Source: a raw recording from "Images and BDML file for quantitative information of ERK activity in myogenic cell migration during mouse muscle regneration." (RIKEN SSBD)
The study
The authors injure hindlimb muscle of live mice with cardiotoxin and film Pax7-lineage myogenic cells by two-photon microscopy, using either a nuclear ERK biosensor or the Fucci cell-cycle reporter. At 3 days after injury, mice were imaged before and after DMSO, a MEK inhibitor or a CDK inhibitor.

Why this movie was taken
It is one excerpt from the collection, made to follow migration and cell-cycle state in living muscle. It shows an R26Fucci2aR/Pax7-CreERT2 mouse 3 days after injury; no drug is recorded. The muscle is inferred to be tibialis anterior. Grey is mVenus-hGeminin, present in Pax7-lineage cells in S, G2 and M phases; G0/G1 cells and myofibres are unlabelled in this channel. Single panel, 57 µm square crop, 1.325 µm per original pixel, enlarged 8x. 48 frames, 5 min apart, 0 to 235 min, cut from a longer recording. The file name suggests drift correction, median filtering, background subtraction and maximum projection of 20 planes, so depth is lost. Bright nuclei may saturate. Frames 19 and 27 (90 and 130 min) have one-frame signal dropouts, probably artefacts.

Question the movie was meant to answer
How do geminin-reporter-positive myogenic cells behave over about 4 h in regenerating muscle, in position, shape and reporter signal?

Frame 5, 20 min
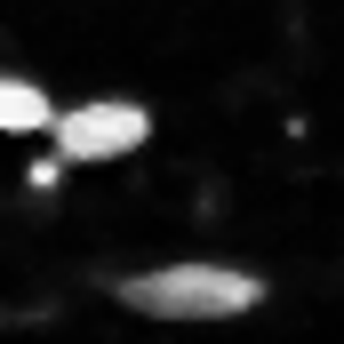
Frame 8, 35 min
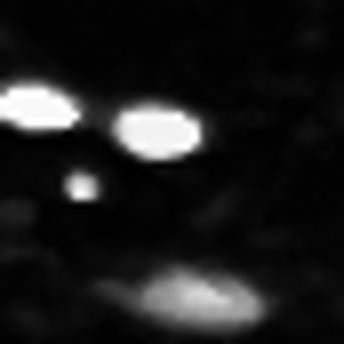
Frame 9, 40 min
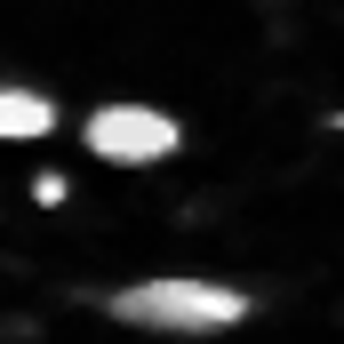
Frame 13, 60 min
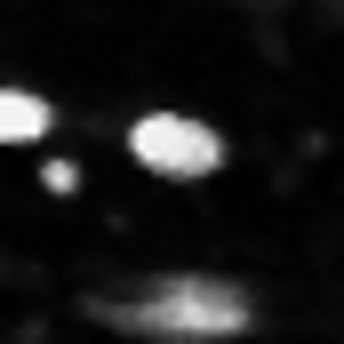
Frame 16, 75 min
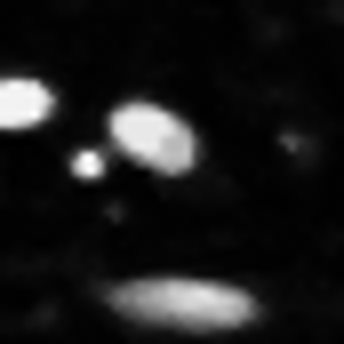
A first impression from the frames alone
A nuclear outlier appears after the squeeze; the gap to the main nucleus stretches to about 20 µm, then both ends recoil toward each other. Seen: the small body is first obvious at 20 min, just after the leader's nucleus bends and jumps forward, and a faint strand joins them then. The centre-to-centre distance is about 12 µm at 20 min and about 20 µm at 50-60 min, then about 11-12 µm at 75 min. In that last step the body moves forward about 5 µm while the leader moves back about 4 µm. Opposite movements cannot be uniform drift. Established: nuclei in tight matrix can bleb or become lobed. Inference: the nucleus may have been caught in two gaps around an obstacle, leaving a lobe on a thin elastic tether. The leader's unexplained retreat would then be tether recoil rather than a decision to turn back. The notes treated the retreat and the body's approach as separate events.

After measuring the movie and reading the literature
A nuclear outlier lags, catches up, then merges
In one cell filmed in regenerating mouse muscle, a small bright body first seen at the rear of a migrating muscle progenitor's nucleus falls up to 21 µm behind, catches up within about 15 minutes and much later merges with it in outline, but the film does not show the two springing toward each other or prove that they are one nucleus.

This is one event in one cell, with no replicate movie and no label for chromatin, envelope or membrane. Nuclear continuity and elastic mechanism therefore could not be tested, and where a tether should be clearest, at full stretch, none is seen in 4 of 4 frames although the same test finds a faint leader-follower haze in all 4.

A geminin-positive progenitor enters at the left, bends and shifts lanes at 10-20 min. At 15 min a small bright body, 4-5 µm across, is seen at its rear, where the leader's nucleus had just been. The image edge cuts the leader before then, so the body may have emerged from it or been uncovered. It first moves forward with the leader, then lags while the nucleus advances; separation reaches 21.1 µm at 55 min.

The gap then falls to 11.3 µm by 75 min. The catch-up is real: the body gains 6.6 µm on the bottom cell in 15 min, a change reached in 0 of 14 other windows. The opposite leader movement is not resolved: -1.5 µm, equalled or exceeded in 13 of 16 other windows. The leader's larger raw step at 70-75 min is shared by the body and bottom cell, and from 75 to 105 min leader and body move back together. The reading of mutual recoil is therefore not supported. One-sided retraction of the cell rear is a simpler account, but is inferred.

Body and leader probably belong together. Spacing is 11.55±0.33 µm in 17 measurable frames from 75 to 170 min, and the gap exceeds a pasted-body blur control in 13 of 17; it does not at 120, 145, 155 and 160 min. From 180 min a neck is visible, and by 220-235 min there is one outline. Its area, 166-190 µm², is near the earlier sum of 169±8, but brightness exceeds the sum, so conservation is only partial. The follower divides and dims while the body stays bright, so the body is not the follower's.

I put same-cell origin at about 70%, divided between a nuclear lobe (40%) and a micronucleus or fragment (30%); debris or another cell remains at 25%. Maximum projection could hide a thin or tilted tether, could turn end-to-end overlap into apparent joining, and could turn depth shear into lateral movement. Median filtering and background subtraction can erase thin strands or alter gaps, and the crop hides the origin.

Nuclear recoil after pore exit is known in cultured tumour cells (PMC6627020), as is fragmentation in narrow channels (PMC12583611). What would be new is a rear outlier lagging and rejoining in living muscle. I found no such report, but the source paper could not be read. Unprojected stacks and a chromatin label would decide.

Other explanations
Identity (sums to 100% with the 70% above):
1. Separate small cell, apoptotic body, debris or labelled material in a phagocyte: about 25%. For: possible uncovering at the image edge; level with the follower's front at 20-55 min (offset -2.1 to +1.4 µm, 8 of 8 frames); independent motion at 60-70 min; gaps without a join. Against: shared motion at 15-25 min, stable spacing, final joining.
2. Part of the follower: about 2%. Against: follower divides and dims, body does not.
3. Chance overlap or other imaging artefact producing the whole story: about 3%. The body is present in nearly every frame.

Mechanism of the closing (separate question):
4. Elastic tether with mutual recoil (first reader): about 10%. For: distance falls 21 to 11 µm; nominal leader change -1.5 to -3.1 µm. Against: leader change not resolvable (13 of 16 windows as large); no tether; from 75 to 105 min leader and body move back together (-4.1, -4.6 µm), after closing has ended.
5. One-sided catch-up of the body by rear retraction or one-sided elastic release: about 65%; the two cannot be told apart at 5-min sampling.
6. Local tissue shear or drift: about 15%. It explains much of the leader's raw backward step; an 8 µm gap closure is far beyond plateau scatter, but depth shear is lost in projection.
7. Independent movement of a separate body: about 10%.

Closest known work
Nearest opened: PMC6627020 (Krause 2019; passages opened): HT1080-Fucci cells in collagen and microdevices; rear release from a pore is linked to rapid forward push and rounding ('recoil'), dampened in S/G2; the authors leave tissue repair to be tested. Same: nuclear shape change and sudden forward motion, Fucci. Differs: tumour cells in vitro, whole nucleus. Left as new, if the body is nuclear: a rear outlier that lags, catches up and joins in living muscle (1 event).
PMC12583611 (passages opened): nuclear fragmentation in HT1080 in 3 µm channels. Differs: in vitro, H2B label, no rejoining in the passages read.
PMC12867410 (review, passages opened): blebs and ruptures, typically at the leading edge of the nucleus. Differs: here at the rear.
PMC5896979 (passages opened): nuclear envelope rupture in devices, said to match intravital studies. Differs: cancer cells.
PMC10309577 (passages opened): constitutively segmented neutrophil nuclei.
PMC7721365 (review, passages opened): myogenic migration; no nuclear lobe or recoil in the passages read.
PMC4833568 and PMC4744135: could not be opened.

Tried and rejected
Mutual recoil: not supported; leader change within ordinary variation in 13 of 16 windows, raw step shared. Tether at maximal stretch: 0 of 4 frames, positive control 4 of 4. Persistent bridge: 13 of 17 frames only. Brightness conservation on joining: fails, 32.6-36.5k against 28.9±1.8k; area agrees in the first two end frames and exceeds by up to about 20 µm² later. 'Stays put from the start': rejected, body advances with leader at 15-25 min and only then lags. Follower origin: rejected by its division. Repeated frames: none. Watershed split some nuclei; whole-object centroids were used. Frames 19 and 27 (dropouts) and 29 (split nucleus) were left out of the spacing series. Splitting at 210 min failed, not used. Saturation reaches 50 µm² per frame.

